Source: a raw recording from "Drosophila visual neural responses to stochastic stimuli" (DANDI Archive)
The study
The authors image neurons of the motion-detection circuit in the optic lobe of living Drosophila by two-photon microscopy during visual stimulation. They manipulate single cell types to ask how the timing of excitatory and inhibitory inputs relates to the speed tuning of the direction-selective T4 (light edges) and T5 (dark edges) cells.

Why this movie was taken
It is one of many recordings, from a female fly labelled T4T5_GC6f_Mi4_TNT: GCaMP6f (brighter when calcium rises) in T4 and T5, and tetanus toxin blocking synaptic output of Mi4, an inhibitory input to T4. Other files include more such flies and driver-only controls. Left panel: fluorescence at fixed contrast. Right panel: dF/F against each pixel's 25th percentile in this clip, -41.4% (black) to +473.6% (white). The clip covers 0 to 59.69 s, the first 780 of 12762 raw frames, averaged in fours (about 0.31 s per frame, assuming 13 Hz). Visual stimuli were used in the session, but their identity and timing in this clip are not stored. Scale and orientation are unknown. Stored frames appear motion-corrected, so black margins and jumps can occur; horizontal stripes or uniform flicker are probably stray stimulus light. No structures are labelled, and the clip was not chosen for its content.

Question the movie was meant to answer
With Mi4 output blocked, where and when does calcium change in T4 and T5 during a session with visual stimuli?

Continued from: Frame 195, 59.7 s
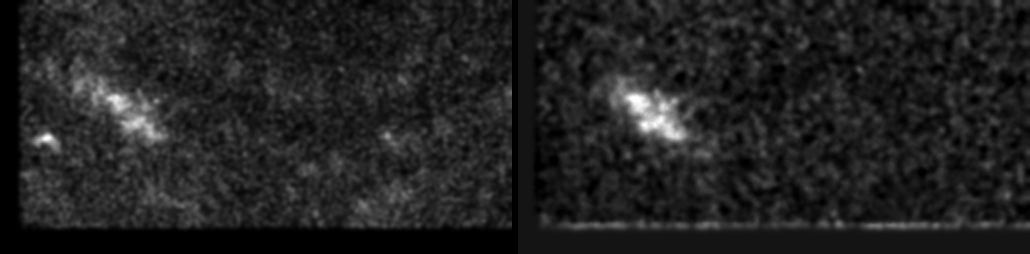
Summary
T4 and T5 compute local motion direction and map visual space point by point; Mi4 normally gives T4 slow inhibition. Here Mi4 output is blocked, and T4/T5 calcium rises in local episodes separated by rests.

A lobed patch of processes is active from 7.1 to 9.2 s. From 10.5 to 12.6 s a wave runs along a strip away from the standing bright spot, and the lobed patch joins again at 12.3 s and passes activity on toward the far border. A small wave follows the start of the same strip at 22.8 to 23.4 s. From 33.8 to 35.7 s activity runs the opposite way, through the lobed patch and its row and then back along the strip, leaving a slow tail to about 40 s. A weak rise appears at 47.7 to 48.6 s, and the strip near the standing spot switches on again at 59.4 s.

Edges crossing neighbouring receptive fields probably drive the waves, with calcium cleared as drive ends. Brain movement complicates 34.5 to 35.1 s.

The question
The movie answers this partly. It shows where and when calcium changes in the mixed T4/T5 population: the strip by the tissue border at 10.5 to 12.6 s (11.7 s is clearest), the lobed row and the strip in reverse at 33.8 to 35.7 s, and the start of the strip again at 59.4 to 59.7 s. The frames at 20.3 and 28.0 s show rest.

It cannot assign these changes to T4 or T5, to lobula plate layers or to particular stimuli. It also cannot say what blocking Mi4 changed. Prompt decay in most episodes argues against runaway activity, but selectivity, speed tuning and modest prolongation need stimulus timing and more driver-only flies.

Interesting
1. Episodes begin every 11 to 14 s (22.8, 33.8, 47.7 and 59.4 s), and the 59.4 s pattern repeats that of 10.8 s about 49 s earlier. Two driver-only control recordings also become active near 22, 33, 46 and 57 to 58 s and repeat their early patterns after about 49 s, so this is very probably a shared stimulus schedule rather than an internal rhythm. Confidence is high for the schedule, low for what was shown. Aligning all 12762 frames to the stimulus log would settle it.

2. The lobed patch and the strip take part in activity running in opposite directions (10.5 to 12.9 s and 33.8 to 35.7 s). This could reflect oppositely tuned terminals lying side by side, T4 and T5 together, or weakened selectivity. Confidence in the reversal is high, in its cause low: between the same two periods, active regions overlap by 46% here and by 32 and 46% in the two controls, so the overlap alone is not evidence for an effect of Mi4. Tracking registered regions during known opposite motion, in Mi4-blocked and control flies, would test it.

3. One spot stays bright at rest with little dF/F change. It could be dense indicator, a process with high standing calcium, or an unhealthy cell. Confidence in its persistence is high, but in its cause low. A calcium-insensitive red marker, a volume scan and controls could separate these.

